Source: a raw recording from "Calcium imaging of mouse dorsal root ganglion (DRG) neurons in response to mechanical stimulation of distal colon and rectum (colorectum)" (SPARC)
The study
The authors record ganglia from T12 to S1, kept ex vivo with nerves and colorectum attached, to characterise how colorectal afferents respond to mechanical and chemical stimuli and where their cell bodies lie.

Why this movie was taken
It is one of many routine recordings, here the L6 ganglion of one female mouse (18.2 weeks, saline group). The file name indicates mucosal shear, fluid flow along the colorectal lining; onset times are not recorded. "Lyr2" may mean a focal layer (unsure). VGLUT2 sensory neurons express GCaMP6f (brighter when calcium rises); widefield. Only a small share of a ganglion's neurons serve the colon. Top panel: fluorescence, reduced in size. Bottom panel: same field, aligned, each spot's rise over baseline relative to its surroundings (black none, white 4%), lightly smoothed in space and time; it hides field-wide changes, and focus shifts, movement or debris can light it up; rings or crescents are probably dust. 175 frames, 0 to about 35 s (timing inferred from this mouse's other recordings); one frame in 12 kept, so brief events can be missed. Scale unknown.

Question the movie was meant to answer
Do any neurons in this ganglion change their calcium signal during mucosal shear, and if so which, when and for how long?

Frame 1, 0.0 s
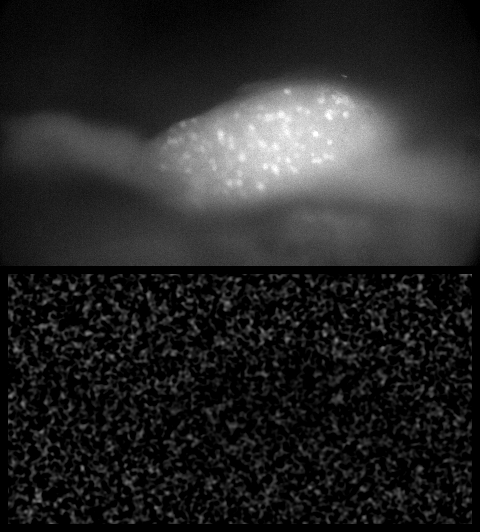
The L6 ganglion is the swelling where sensory cell bodies cluster, and nerve bundles leave it on either side, one toward the periphery and one toward the spinal cord. Each neuron has a single axon that splits into a branch to the body and a branch to the cord. In mice, L6 colorectal afferents travel mostly in the pelvic nerve, and some of their endings in or near the mucosa respond to light stroking or shear. When an ending is deformed, mechanically gated channels depolarise it. The resulting spikes travel up the axon and can invade the cell body, where voltage-gated calcium channels open and GCaMP6f brightens. A cell body thus reports firing that began centimetres away, and the experiment asks which few of them the flow recruits.

For now the ganglion is nearly quiet. Dozens of VGLUT2-lineage somata stand out over a diffuse glow, probably from deeper cells and axons, but this steady brightness reflects reporter level, resting calcium and focal depth, so it does not mark active cells. One soma-sized patch, deep in the tissue between the main cluster and the rounded end of the ganglion, is faintly raised by just under 1%. It stands only a little above the grain, so it could be a neuron already firing slowly or chance. Whether flow has started is unknown, and a single frame cannot exclude slow or field-wide activity.

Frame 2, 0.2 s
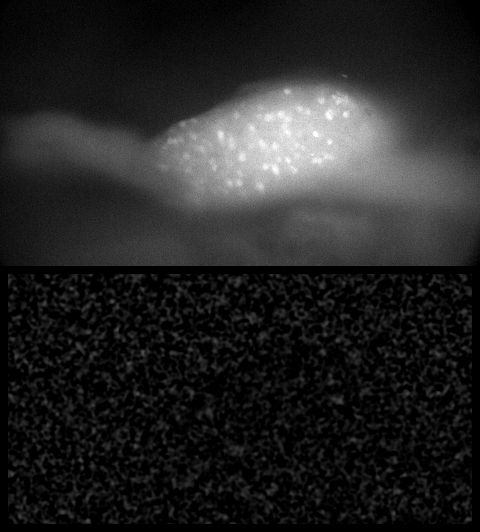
The ganglion stays nearly quiet across this fifth of a second. The same somata keep their relative brightness, and none shows a new calcium rise. In this type of preparation a single spike lifts GCaMP6f in an in-focus L6 soma by about 3% and the signal clears in 1-2 s (PMC6513768), so the lack of change argues against a volley arriving just now in well-focused cells. Spikes in deep or defocused cells would be diluted and could be missed.

The grain in the change map dims inside and outside the ganglion alike, so this is noise or smoothing, not neurons lowering their calcium. The one faint patch, well inside the ganglion toward its rounded end and away from the bright upper cluster, keeps its place and its strength while the grain falls around it. That favours a real, low calcium elevation, perhaps slow ongoing firing in a deep neuron, although smoothing in time could carry a chance patch over. Whether flow has begun is still unknown.

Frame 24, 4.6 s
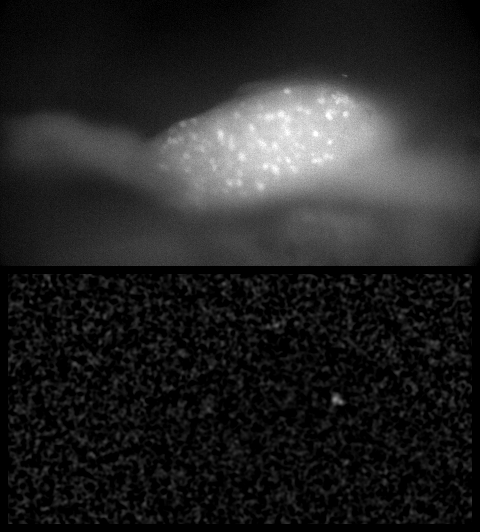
One spot within the ganglion, probably a deep sensory neuron, is raising its calcium. It was already slightly elevated at the start, stays level until about 1.6 s, climbs to a peak at about 3.4 s, and has eased a little by 4.6 s, when its brightest part is still about 2% above baseline. It holds its place while the other somata keep their relative brightness, which favours local calcium entry over general movement.

A single burst would lift GCaMP6f within a few hundred milliseconds, so this climb over nearly two seconds suggests repeated spikes whose calcium adds up. The spot matches no bright resting soma, so the cell is probably deep or dimly labelled. The same place is also active from the first moment of a distension recording in this focal layer, which makes a passing particle unlikely and suggests ongoing firing.

At about 4.6 s the whole ganglion is nudged by a small fraction of a soma's width. The two other shear recordings of this ganglion that I compared show the same step at the same time, so flow probably starts only now. If so, this neuron began firing before it, and its rise is not a shear response.

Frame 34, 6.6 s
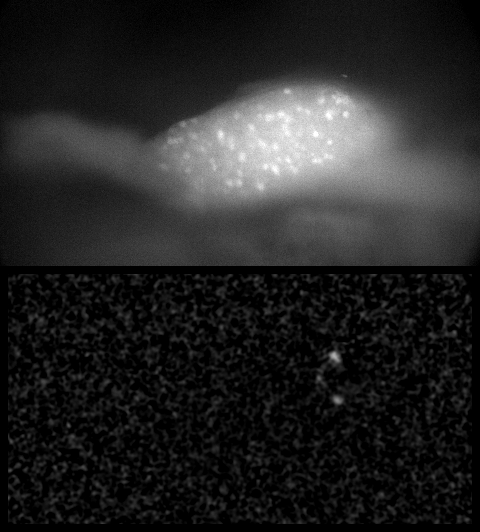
The ganglion now recruits several cells together, as expected if flow has just reached their endings. From about 4.8-5.0 s, a few tenths of a second after the nudge at 4.6 s, a rise appears at the bright upper cluster and another, more diffuse, between it and the earlier lower spot. The upper one climbs steeply and reaches nearly 3% at its brightest part by 6.6 s. The middle one peaks near 6.0 s at a much lower level and has lost about a quarter of that by 6.6 s. A still fainter patch toward the nerve exit rises with them.

The upper rise begins on its neighbour's side and then settles on its final place. This looks like two adjacent neurons, the first responding weakly and early, because in distension recordings of this ganglion the same two positions brighten as separate cells. The arc-like arrangement is then chance.

The nudge alone does not explain the rise: it is a sudden step whereas the signal builds over about a second, and in another focal layer the same step occurs with no rise here. The lower spot stays raised with no clear change at flow onset, as a cell firing on its own would.

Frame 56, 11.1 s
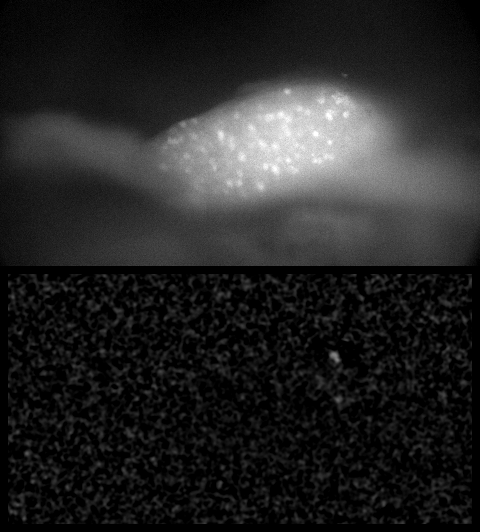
The active neurons in the ganglion now follow separate time courses. The lower one holds its plateau until about 8.9 s and then declines gradually; at 11.1 s it is still near 0.9%, a little over half its peak. GCaMP6f in DRG somata usually returns to baseline within 1-2 s of a spike (PMC6513768), so a decline this slow reflects firing that is thinning out, with pumps and mitochondria gaining on calcium entry, not simply the indicator recovering.

The upper one peaks at about 7-8 s and remains strongly raised at 11.1 s, at roughly three quarters of its peak. Repeated spiking is needed to keep it there, probably driven by continuing flow, and the partial decline would be adaptation of its ending. Its centre stays within a small fraction of a soma's width, which a drifting particle would not do.

The middle patch fluctuates: it brightens again near 8.2 s, sinks by about 9.5 s and starts to return near 11 s. It may be one or more deeper cells firing intermittently. No other soma clearly joins in, so recruitment remains sparse.

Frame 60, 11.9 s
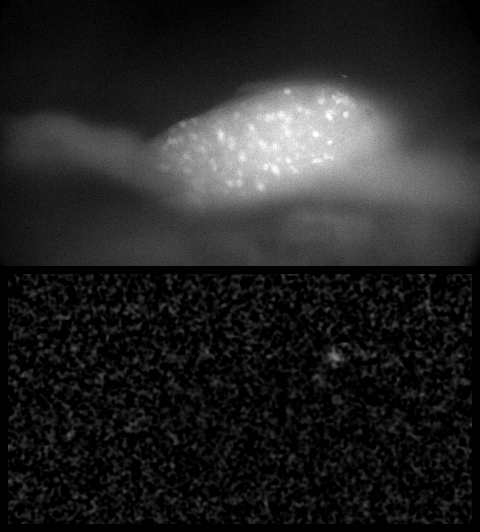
The upper neuron in the ganglion is still firing enough to keep its calcium raised. Its core does not fade between 11.5 and 11.9 s; it brightens slightly and keeps its centre and width while a faint halo grows around it. Such a halo would fit scattered light from a soma below the focal plane as a few more spikes arrive, or a weakly active neighbour. The short arc beside it is a fixed speck just beyond the ganglion's edge that flickers at other moments too, so it says nothing about the neuron.

The middle patch is also a little brighter again, so upper and middle cells may be sharing a small renewed drive from the flow, although smoothing leaves the timing loose.

The lower neuron keeps declining and is at about 0.6%, roughly a third of its peak. Its firing has probably become sparse, so its pumps are lowering calcium faster than spikes bring it in. No other soma clearly joins in.

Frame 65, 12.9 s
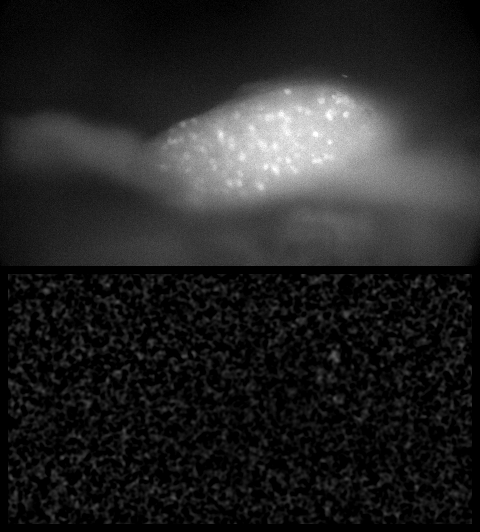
The upper neuron in the ganglion is firing less, so its calcium begins a clear step down. It stays strong until about 12.5 s and then loses about a quarter of its signal within half a second; at 12.9 s it is near 1%, about half its peak and well above the grain. A fall this fast is about what GCaMP6f allows once spikes become rarer, as calcium extrusion and uptake overtake entry.

The core fades in place, keeping its position to within a small fraction of a soma's width, as a neuron should. The middle patch also stays weakly raised through this second, so more than one cell is still active.

The lower neuron shows only a faint residue of about 0.6%, with no clear second response, and no other soma clearly joins in. The ganglion has made no second sudden step in position since 4.6 s, so flow is probably still running. If so, the fall is better explained by adaptation of the endings than by loss of the stimulus.

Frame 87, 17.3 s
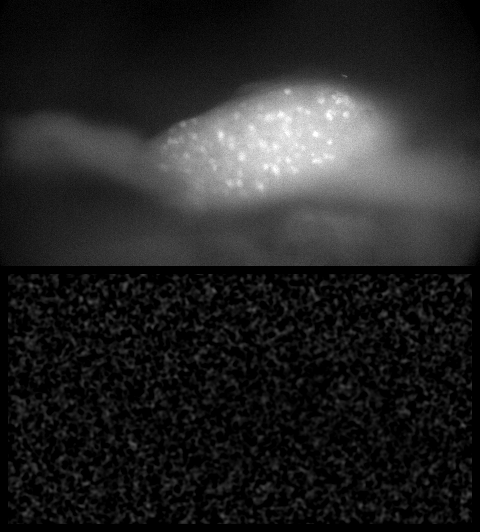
The ganglion's response winds down, but not smoothly. After its step down, the upper neuron brightens once more, from about 0.9% to 1.5% at 14.1 s, and loses it again within about half a second. A short group of spikes superimposed on the falling calcium would do this. Its signal then sinks to within the grain at about 16 s, some 11 s after it rose, with at most a slight residue at 17.3 s.

The middle patch is gone by about 14 s. The lower neuron reaches the grain by about 14.5 s and shows one faint, brief rise near 15.6 s, which could be an isolated spike in a deep cell and does not amount to a second episode. Its total elevation has lasted at least 14 s, because it was already raised when recording began.

Every change stays in place, which fits neurons and not a drifting particle. No sudden step in the ganglion's position accompanies the decline, so the flow has probably not stopped. Adaptation of the endings is therefore the likelier reason for the silence, although that rests on reading the 4.6 s nudge as flow onset.

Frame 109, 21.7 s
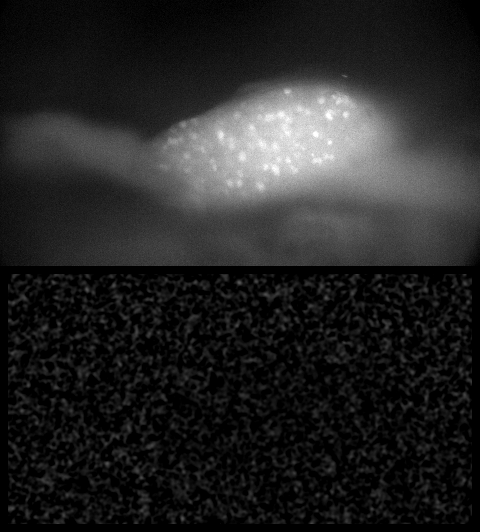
The ganglion is mostly quiet through these four seconds, but the upper neuron stirs again. From about 19.7 s its site brightens to roughly 0.9%, is strongest near 20.1 s and has largely faded by 21.7 s. The rise sits exactly where that neuron was active before and lasts longer than the surrounding flickers, so it is probably a small late response, perhaps one or two spikes in a neuron below the focal plane. A similar flicker at the nerve end lies in dim tissue, where the grain is coarser, and carries less weight.

If flow is still running, the upper ending is adapted but not silent: it fires strongly at first and then only occasionally. Many mechanoreceptors settle into sparse firing under a steady stimulus in this way. Small changes in flow or spontaneous spikes could look the same.

The lower and middle sites stay at baseline, and no other soma-sized rise holds its place. Single spikes in well-focused cells should have shown, since each raises GCaMP6f by about 3% (PMC6513768), but spikes in deep cells could go unseen.

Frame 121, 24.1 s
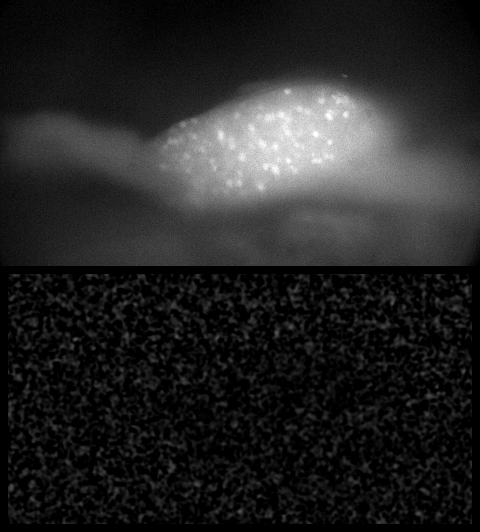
The ganglion falls quiet. The last trace of the upper neuron's small rise sinks into the grain by about 22.7 s, and no other soma shows a calcium rise that holds its place from one sampled moment to the next. The lower and middle sites stay at baseline, and the few brighter grains, some of them outside the ganglion, come and go like noise.

Flow is probably still on, because the ganglion has not made a second sudden step since the one at 4.6 s. No detectable neuron is therefore following the stimulus tonically during this stretch: those recruited at its start have adapted, and the others are below threshold, unconnected to the colon or outside this focal plane. The upper neuron's small rise near 20 s shows that it could still fire, so the quiet reflects a low firing rate and not a lost connection. Low-rate firing in deep cells could still be missed, as could a slow shift shared by the whole ganglion, which the change map hides.

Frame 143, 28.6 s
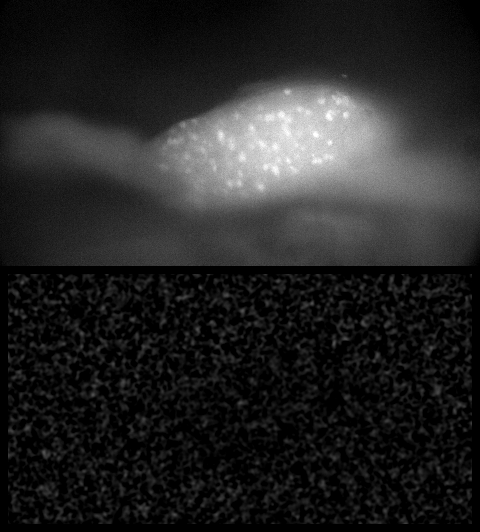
The ganglion stays quiet through what is probably the end of the flow. At about 26.5-26.7 s it steps back by a small fraction of a soma's width, opposite to its step at 4.6 s, and the two other shear recordings of this ganglion that I compared do the same at the same time. A stimulus lasting about 22 s is the simplest reading, although it is inferred from movement and not recorded.

No soma-sized calcium rise follows, and the lower, middle and upper sites all stay at baseline, so stopping the flow triggers no detectable off-response here. The step also acts as a control: a movement similar in size to that at onset lights up none of these sites, which supports reading the earlier rises as calcium and not as displacement.

The brightest flickers come and go, many of them outside the ganglion, where less light makes the measurement noisier. Over the bright tissue a sustained rise of 1-2% like the earlier ones would be detectable, though a few spikes in a deep soma might not be.

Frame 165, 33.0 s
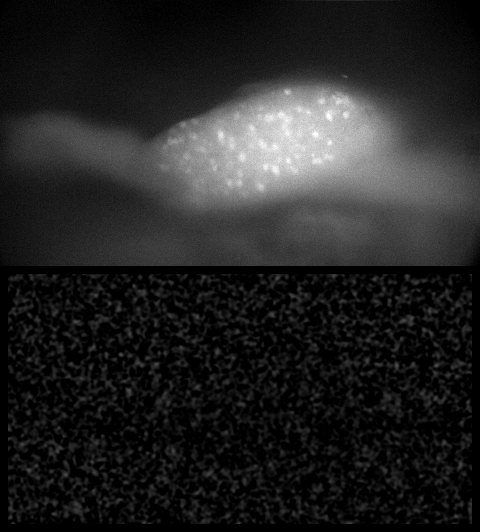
The ganglion stays quiet for another 4.4 s, with the upper, middle and lower sites at baseline and no somatic calcium rise that holds its place. The strongest flicker, at about 29.4 s, is a compact spot near where the ganglion narrows into the nerve, beside the main cluster of somata rather than clearly on one of them. It lasts under a second and lies in dim tissue where the grain is coarser. A few spikes in a small or deep soma could make so brief a GCaMP6f transient, but so could noise, so I do not count it.

From about 32.7 s the whole field dims, including areas outside the ganglion, so this is a change in illumination or stray light and not neurons lowering their calcium.

Flow has probably been off since about 26.6 s, and the neurons show neither an off-response nor renewed spontaneous firing. The lower neuron, active before flow began, has not resumed. Detectable activity was therefore concentrated in the first 16 s, with only a small late rise at the upper site near 20 s.

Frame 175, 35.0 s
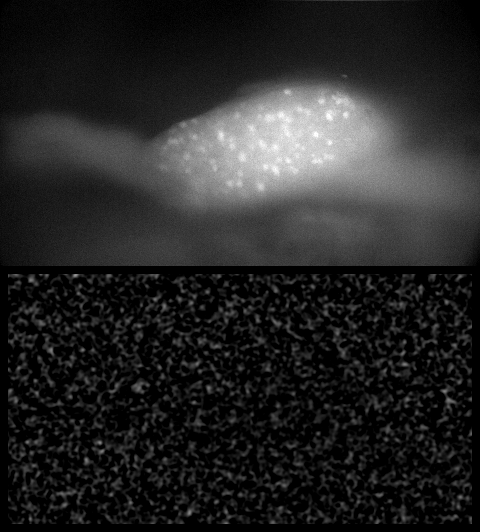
The ganglion ends the recording quiet. No soma holds a calcium rise over these last two seconds, and none of the earlier sites reactivates. The grain strengthens at 35.0 s across tissue and surroundings alike, probably because smoothing in time has fewer frames to average at the end, so it does not report a late volley. A faint patch from about 34.4 s lies where the nerve joins the ganglion, along its outer edge and away from the main somata, and shifts by about its own width by 35.0 s. A neuron would brighten in place, so drift or noise fits better.

Over the whole recording, the lower neuron was active from the start until about 14 s, before and independently of the probable flow onset. The upper neuron and the weaker middle patch rose together at about 5 s, just after it, and the upper one adapted over some 11 s, with a small late rise near 20 s. That makes the upper site the best candidate for a shear response and the middle one a weaker candidate. Because flow timing is inferred from movement, the link is likely but not proven, and sparse activity in deep cells or a field-wide change cannot be excluded.

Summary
Colorectal sensory neurons in the L6 ganglion send one axon branch to the gut and another to the spinal cord. Known physiology predicts that shear on an ending opens mechanically gated channels. Spikes then reach the soma, calcium enters, and GCaMP6f brightens.

Most of the ganglion stayed silent. One deep site was already slightly raised at the start, climbed from about 1.6 s to a peak near 3.4 s, held a plateau of roughly 2% until about 9 s, and declined to the grain by about 14 s. At about 4.8-5.0 s a second site, at the bright upper cluster, and a weaker patch between the two rose together. The upper site reached nearly 3% at 7-8 s, brightened briefly again at 14.1 s, sank into the grain at about 16 s, and showed a small further rise near 20 s. The middle patch fluctuated and ended by about 14 s.

The ganglion itself was nudged at about 4.6 s and stepped back at about 26.6 s, as in two other shear recordings of it. Flow therefore probably lasted from 4.6 to 26.6 s. The upper and middle cells would then be recruited within half a second of onset and adapt while flow continued.

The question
Yes, probably. The best candidate for a shear response is the upper site, from about 5 s to about 16 s, with a small recurrence near 20 s. The middle patch, from about 5 s to 14 s, is weaker and may hold more than one cell. The lower site was active before the probable onset, so it more likely reports ongoing firing. The frame at 4.6 s shows the lower site alone, 6.6 s shows all three, 12.9 s shows them waning, and 24.1 and 35.0 s show them quiet.

A drifting particle is unlikely: every site keeps its place, and the same positions are active in a distension recording from this focal layer, the upper and middle ones in step with its distensions. None matches a bright resting soma, so the cells are probably deep or dim. Onset and offset of flow are inferred from movement and not recorded. The absence of other rises does not cover deep sparse spikes, field-wide changes or cells outside the focal plane.

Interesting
1. The upper and middle cells faded by 14-16 s although flow probably continued to 26.6 s. This suggests adaptation, with only occasional later firing. Confidence is moderate, because flow timing is inferred. Logged flow with several durations, and pelvic nerve recording, would test it.

2. The upper and middle positions also respond to distension in other recordings. If each is one neuron, it resembles the muscular-mucosal class, which responds to both stimuli and made up 18% of L6 colorectal afferents in earlier work (PMC6513768). Confidence is low to moderate, because blurred neighbours may overlap. Confocal imaging during both stimuli would separate them.

3. The lower neuron fires without regard to either stimulus: it rises before the probable flow onset here and is active from the start of the distension recording. It may be spontaneously active or not serve the colon. Confidence is moderate. Recordings without stimulation, and retrograde tracing from the colorectum, would tell.

